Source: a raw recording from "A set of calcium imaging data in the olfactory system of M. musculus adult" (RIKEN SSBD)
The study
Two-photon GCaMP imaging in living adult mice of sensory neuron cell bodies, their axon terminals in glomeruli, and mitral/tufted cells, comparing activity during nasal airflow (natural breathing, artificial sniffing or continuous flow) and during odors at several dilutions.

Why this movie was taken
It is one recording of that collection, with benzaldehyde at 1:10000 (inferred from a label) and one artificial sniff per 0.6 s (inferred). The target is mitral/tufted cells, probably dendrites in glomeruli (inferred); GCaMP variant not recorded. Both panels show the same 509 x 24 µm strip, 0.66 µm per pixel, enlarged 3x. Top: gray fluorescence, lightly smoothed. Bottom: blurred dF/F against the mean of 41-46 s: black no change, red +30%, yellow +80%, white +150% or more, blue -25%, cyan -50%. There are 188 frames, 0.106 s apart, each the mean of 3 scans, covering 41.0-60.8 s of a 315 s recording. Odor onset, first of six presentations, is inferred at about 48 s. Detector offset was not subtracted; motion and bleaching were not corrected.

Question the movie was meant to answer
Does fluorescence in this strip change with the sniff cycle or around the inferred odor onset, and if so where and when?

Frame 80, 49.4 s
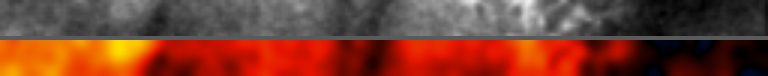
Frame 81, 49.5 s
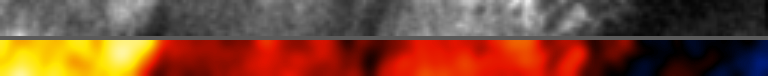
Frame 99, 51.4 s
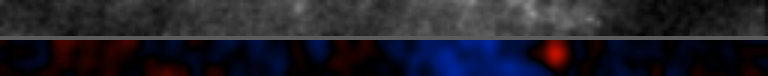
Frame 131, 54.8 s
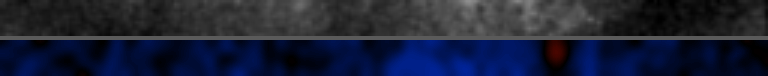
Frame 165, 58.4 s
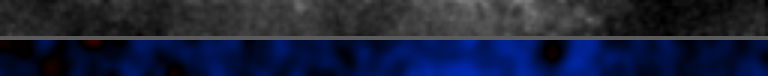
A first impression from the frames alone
After the odor, the 0.6 s upswings shrink selectively in the odor-driven central tufts while troughs keep their depth. Seen: central upswings average about 4% from 50.3 to 57.5 s, against about 15% before odor. Troughs stay near 14-18% below the mean, and flanking tissue keeps near-normal upswings. At 55.1, 55.6 and 56.2 s much of the central zone is at or below its mean while its neighbours are above theirs. Inference: a brief odor volley may leave a glomerulus-specific reduction of airflow-driven input lasting seconds, through receptor-neuron adaptation, presynaptic inhibition or lingering interneuron inhibition. A pure multiplicative dimming (bleaching, or absorption by increased local blood volume) should also deepen the troughs, so it fits less well alone. Caution: at 46.6 and 47.1 s, before odor, the central tufts were already below their mean while part of the intermediate tissue was not, so cycle phase or slow drift may contribute.

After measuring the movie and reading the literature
Sniff pulses weaken most where odor responded
In one recording, after a roughly one-second odor response in a mouse's smell center, all 12 following sniff pulses in one responding patch were smaller than its usual pulse, by about a quarter on average, while nearby tissue lost less and the far end did not clearly change.

What could not be tested comes first. This is one odor presentation in one recording. Blank sniff trains, the other presentations, a reference channel and sensory terminals were not available, so the cause is inferred.

In this strip of mouse olfactory bulb, labeled as mitral/tufted tissue, fluorescence rises and falls with each 0.6 s artificial sniff. The rhythm is strong before odor and absent under continuous airflow. The odor response begins near 48.8 s and lasts just over a second. The rhythm then returns, but weaker in the central tufts. All 12 of 12 cycles between 50.8 and 57.7 s have smaller peaks and amplitudes than the pre-odor median, and 9 of 12 peaks fall below the pre-odor minimum. Mean peaks drop from 13.2% to 3.4%, while troughs move from -12.6 to -15.2%. Amplitude is 0.73 of its earlier value (0.62-0.85).

The loss is graded. Intermediate tissue and right tufts also have 12 of 12 amplitudes below their medians, at ratios of 0.87 and 0.83; the far right has 6 of 12 and a ratio of 0.96. Central loss exceeds theirs, but block tests give only p = 0.029, 0.029 and 0.057. Cutting the strip into bins without choosing a region gives the same place: of 22 rhythmic bins, the 6 with ratios below 0.8 are the central 6. Peaks partly recover after 58 s; amplitude recovery is not significant.

Uniform dimming is a poor sole explanation: planted on the pre-odor data it lowers peaks and troughs equally, unlike the record. A small added dimming, depth movement or chance variation in a single trial remain possible. Averaging three scans per frame blunts peaks equally before and after odor, and clipping was absent.

The continuous-airflow movie is mixed evidence. Its central zone dips to -15% just after the odor, but no sustained deficit follows.

The best reading is a temporary reduction of airflow-driven excitation, strongest in a zone that both responded to odor and pulsed strongly. These two properties are confounded. The left area, with the largest odor response, shows no loss, but its rhythm is too small to judge. Sensory-neuron adaptation, presynaptic inhibition and interneuron inhibition were not separated.

The general phenomenon is known: PMC13066794 reports seconds-long suppression of odor-responding mitral/tufted glomeruli after odor. What is left as possibly new is the sniff-by-sniff form. The probable source paper was not readable. All six presentations with blank sniff trains, then terminal imaging, would decide.

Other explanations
1. Uniform dimming alone (bleaching, focus, blood absorption): about 8%. A planted 0.914 dimming gives 0.914 for both peaks and troughs; observed 0.914 and 0.970. For: troughs do fall about 3%, so a small dimming may be added. Depth movement and blood volume have no control.
2. Slow or chance variation in one trial: about 17%. For: pre-odor single-cycle peaks range 6-20%; block tests reach only p=0.029-0.057; central stays low against neighbors at 59.4-60.9 s (-5.0%). Against: 12 of 12 cycles; pre-odor neighboring cycles are not positively correlated (lag-1 r -0.45 for peaks, -0.59 for amplitudes).
3. Weaker air delivery after odor: about 3%. Against: far-right ratio 0.96; but a smaller loss in intermediate tissue and right tufts leaves room for a partial share.
4. Indicator saturation or slow calcium clearance: about 2%. Left-over calcium should raise troughs, and they fall; a mix with dimming is possible.

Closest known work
Nearest: PMC13066794 (opened in part). Mitral/tufted glomerular dendrites in awake mice; glomeruli that respond to odor are suppressed after it, for seconds. Same: cell class, compartment, time scale. Differs: 5 s odor; the passages read do not separate sniff peaks from troughs and use no controlled airflow. Left as possibly new: only the sniff-by-sniff form, smaller peaks over nearly fixed troughs, in one trial.
PMC4585128 (opened in part): 30 s odor reduces later odor responses for minutes, attributed to peripheral adaptation. Differs: long odor, tested with odor rather than air.
PMC8059884 (opened in part): suppressed mitral/tufted calcium nearly always comes with reduced glutamate input; concerns mainly the odor period.
PMC13116878 (opened in part): airflow contributes to glomerulus-specific basal activity; no brief post-odor test in the passages read.
PMC7378796 (opened in part): sniff-locked calcium without odor; no post-odor weakening in the passages read.
PMC5719977 and PMC4140790 (abstract openings only): adaptation of mitral cells to background odor; short-term adaptation of sensory neurons.

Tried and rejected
- Projection, averaging and display: each frame averages 3 scans and there are about 5.7 frames per cycle, so true peaks are blunted, but equally before and after odor and in every region. The excerpt is 20 s of 315 s and one of six presentations, so it cannot show repetition. Gray panel central pixels at 0 or 255 before and after odor: none. Gray and color panels agree (ratio 0.73 each). The strip is one optical section: depth movement remains untested.
- Lateral motion: within about +/-0.25 px apart from one early frame; a planted 1 px shift was recovered. An earlier registration attempt failed on a library argument.
- Texture correlation fell after odor (0.81 to 0.74). A long-lasting bright spot lies inside the registered area and probably explains it, but focus change is not excluded.
- Loss caused by odor drive: not shown; odor response and prior sniff amplitude are confounded.
- Full recovery: not shown.
- Strict selectivity for the central zone: rejected; the loss is graded.
- Pulse weakening in the continuous movie: not testable.

